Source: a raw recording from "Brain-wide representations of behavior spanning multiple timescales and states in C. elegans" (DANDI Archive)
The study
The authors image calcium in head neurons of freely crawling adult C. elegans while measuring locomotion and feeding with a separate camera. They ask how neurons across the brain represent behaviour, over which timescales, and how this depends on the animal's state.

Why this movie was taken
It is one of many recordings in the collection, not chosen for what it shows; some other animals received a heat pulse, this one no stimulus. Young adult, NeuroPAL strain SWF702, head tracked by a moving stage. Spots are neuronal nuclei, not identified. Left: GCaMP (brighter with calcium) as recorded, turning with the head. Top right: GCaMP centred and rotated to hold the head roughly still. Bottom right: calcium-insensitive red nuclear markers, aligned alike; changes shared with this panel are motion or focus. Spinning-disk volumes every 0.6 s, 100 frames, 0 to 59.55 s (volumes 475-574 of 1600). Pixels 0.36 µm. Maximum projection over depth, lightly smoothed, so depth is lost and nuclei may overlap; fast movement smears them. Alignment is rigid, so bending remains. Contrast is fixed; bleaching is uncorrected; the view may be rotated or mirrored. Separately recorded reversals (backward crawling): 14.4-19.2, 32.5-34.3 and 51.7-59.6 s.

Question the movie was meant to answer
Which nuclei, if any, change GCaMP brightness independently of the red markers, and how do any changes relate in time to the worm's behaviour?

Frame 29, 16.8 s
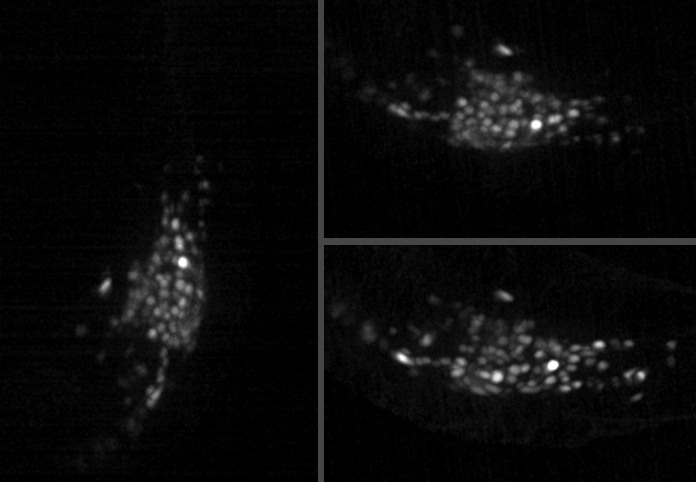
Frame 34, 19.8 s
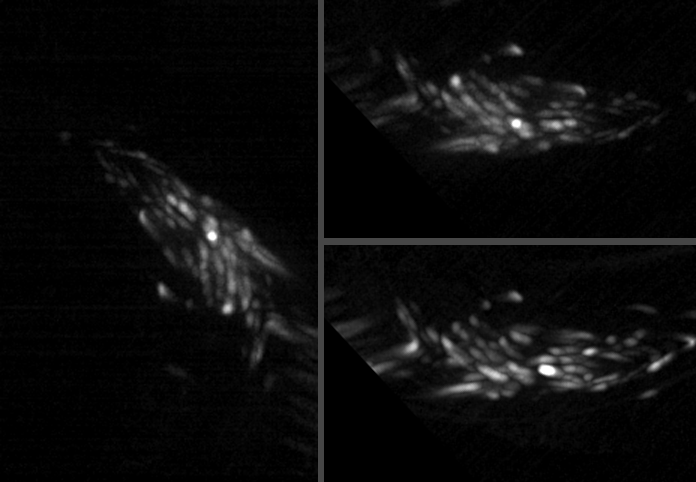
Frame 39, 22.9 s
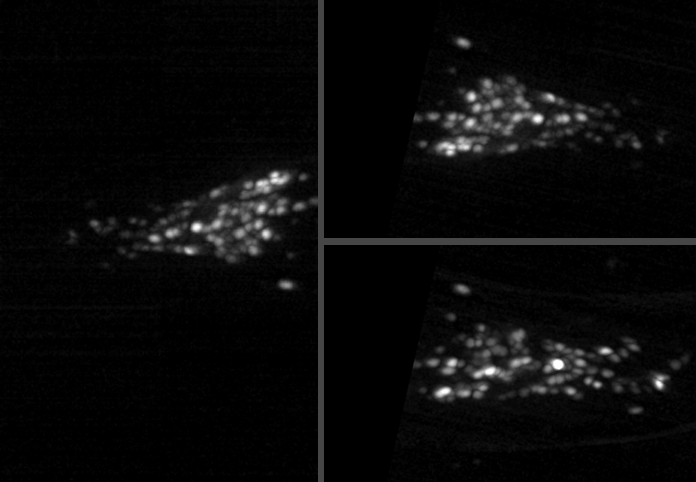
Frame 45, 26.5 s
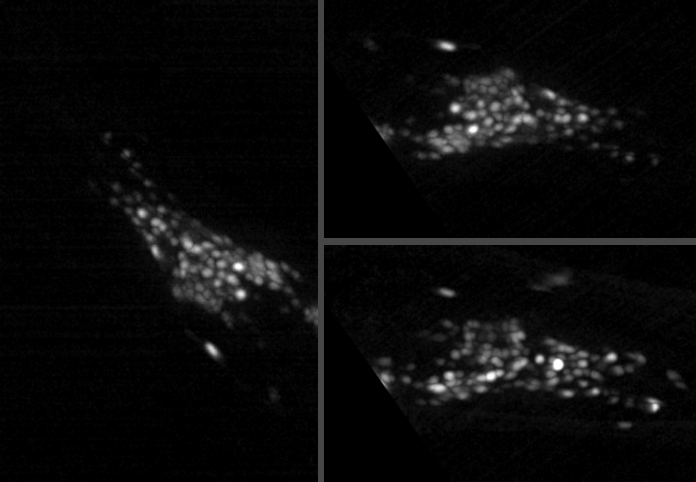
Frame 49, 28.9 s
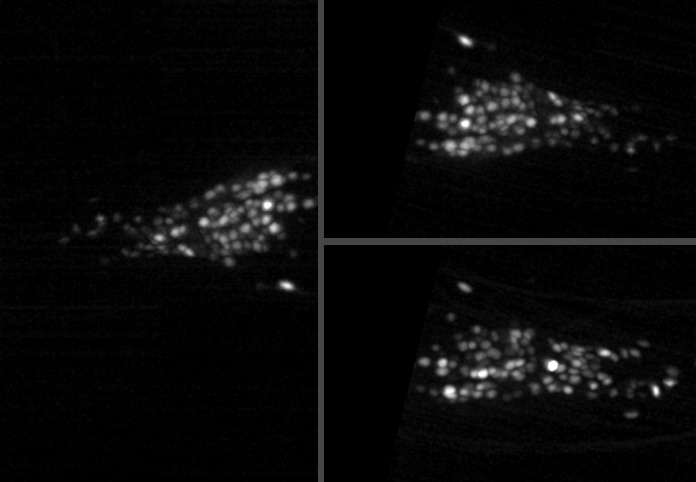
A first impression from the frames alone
The isolated cell shifts toward the nose relative to the brain at every reversal, and back again in forward crawling. In the aligned panels the isolated nucleus lies well behind the gap nucleus in forward volumes, whichever way the head swings. In all three reversals it moves forward and at times lies almost abreast of the gap nucleus (16.8-19.8, 33.7-34.3, 53.5 and 57.1-57.7 s). It is behind again by 21.7 s, and by 34.9 s, one volume after the second reversal's scored end. The red panel shows the same shift, so it is real geometry, not calcium. The brightest red nucleus holds its aligned place in most volumes, and the nose-to-landmark distance shortens much less by eye, so uniform foreshortening or stage motion is a poor explanation. Forward volumes with similar head heading (3.0-9.6 s) lack a shift of this size. In the third reversal the offset also varies with the bend (smaller at 53.5 and 57.1-57.7 s, larger at 55.3 s). Inference: the ganglia, bound to the pharynx, may slide backward relative to the body wall during reversals, or the body wall on that side may shorten. Such strain could deform neurites or drive proprioceptors, and it could also confound tracking of the posterior pair.

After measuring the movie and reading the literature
One worm's head shortens in parts of reversals
In one worm, during parts of all three of its recorded backward runs, an isolated nucleus behind the brain came about 16 micrometres closer to it in the flattened image, but the effect was not shown in any of five other worms.

Two limits come first. The effect did not repeat in any of five other worms, and the decisive test, distances in 3D along the body axis, could not be run because only depth projections of 100 of 1600 volumes were supplied.

Within this worm the observation is real. An isolated elongated nucleus trails the brightest nucleus beside the nerve-ring gap by 34.5 µm in forward crawling and 18.6 µm in reversal (95.8±13.0 vs 51.6±21.0 px). The gap fell below 60 px in all three reversals, in 18 of 27 reversal volumes, and in only 2 of 73 others, both just after the first reversal. It was not sustained: six reversal volumes were within the forward range, and the gap reopened during the third reversal before closing again. The red marker shares the shift, so it is geometry, not calcium.

The nose-to-landmark distance did not shorten, but the posterior ganglion did, by about 14-16%. Some reversal fits failed, leaving one or two volumes for the second bout. A second isolated nucleus kept a similar average spacing from the first (67 vs 64 px), leaning towards the two moving as a unit; yet spacing was noisy and only 35-37 px at two volumes near onset. Sliding and local wall shortening are not separated. Where the isolated cells sit, what force acts, and whether any proprioceptor responds are untested.

Could processing have made this? Rigid alignment cannot, since straight-line distance also shrinks. Projection could, if the head tilted in depth by about 35 µm without shortening the nose; the coverslip makes that unlikely but not excluded. Bending explains 23% of variance against 61% for reversal state, and adds to it (0.70 together); the contrast is weakest in the lowest-curvature bin, 50 vs 70 px. Axial drift and sharpness do not track the gap, though motion within a volume was not measured. Excerpting limits the evidence to three bouts.

Elsewhere, ganglion scale showed no reversal effect in five of five worms and went the opposite way in one. The only cleanly testable comparable nucleus did not move (277 vs 278 px). Strong contraction peculiar to this worm, which coiled at other times, is as good a reading as reversal itself.

The source paper could not be opened. The nearest paper opened, PMC12912725, already reports non-rigid head warping. What remains new is only that, in one worm, an axial shortening coincides with parts of its reversals. It is worth a 3D check, mainly as a possible confound for neuron tracking.

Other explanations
1. In-plane neck bending as main cause (about 12%). Curvature proxies alone R2 0.23, reversal state alone 0.61, both 0.70, so bend adds something. At matched curvature reversal/forward means are 50/70 (n=7/6), 51/97 (6/38), 52/102 (6/24), 53/91 px (8/5). The lowest bin is the weakest, and its forward volumes include frames 34-35, just after a reversal. The proxy is a quadratic through nuclei, not a centreline.
2. Out-of-plane tilt (about 13%). Would need about 35 µm of hidden depth without shortening the nose (inference); the lab says the coverslip prevents rotation about that axis. Not closed without 3D.
3. Scan shear (about 5%): mean axial drift 0.3 vs 0.5 px/volume, r=-0.11 with dx; drift within a volume was not measured.
4. Blur or mistracking (about 5%): sharpness 0.116 vs 0.115, r=-0.06; one candidate per frame. Some reversal volumes are visibly smeared.
5. Calcium change: excluded by the red channel.
Local shortening of the wall is a sub-case of real shortening and stays open.

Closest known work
Nearest opened: PMC12912725 (passages). Same lab and set-up; reports that the head bends and warps non-rigidly. Left as new: only the timing of an axial shortening with reversals, in one worm.
PMC8439659 (passages): neurons may be compressed during head bends, giving motion artefact corrected with RFP. Same concern; not axial, not tied to reversals.
PMC5436637 (opened): tracking in a deforming brain; no matching passage found.
PMC6010301 (abstract only): SMDD senses stretch from head muscle contraction; bears on speculation only.
PMC10836760, PMC4776525: not available.

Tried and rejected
Affine axial scale as a cross-animal test: reversal vs forward medians with two references each were 0.994/1.008 and 0.988/0.998 (369), 0.957/0.919 and 1.048/0.979 (392, opposite sign), 0.955/0.956 and 1.007/1.006 (388), 0.981/0.966 and 0.984/0.999 (380), 1.042/1.018 and 0.930/0.937 (377). No effect claimed. Single bouts dipped (second bout in 369: 0.95, 0.93; first in 380: 0.84, 0.93), and onset averages show brief dips of about 10% in 369 and 377; small, partly smeared, not claimed. One reversal fit gave an impossible scale (frame 55) and such fits were excluded. Automatic tracks in 369 and 380 mixed identities. The isolated cell cannot be named from this projection.

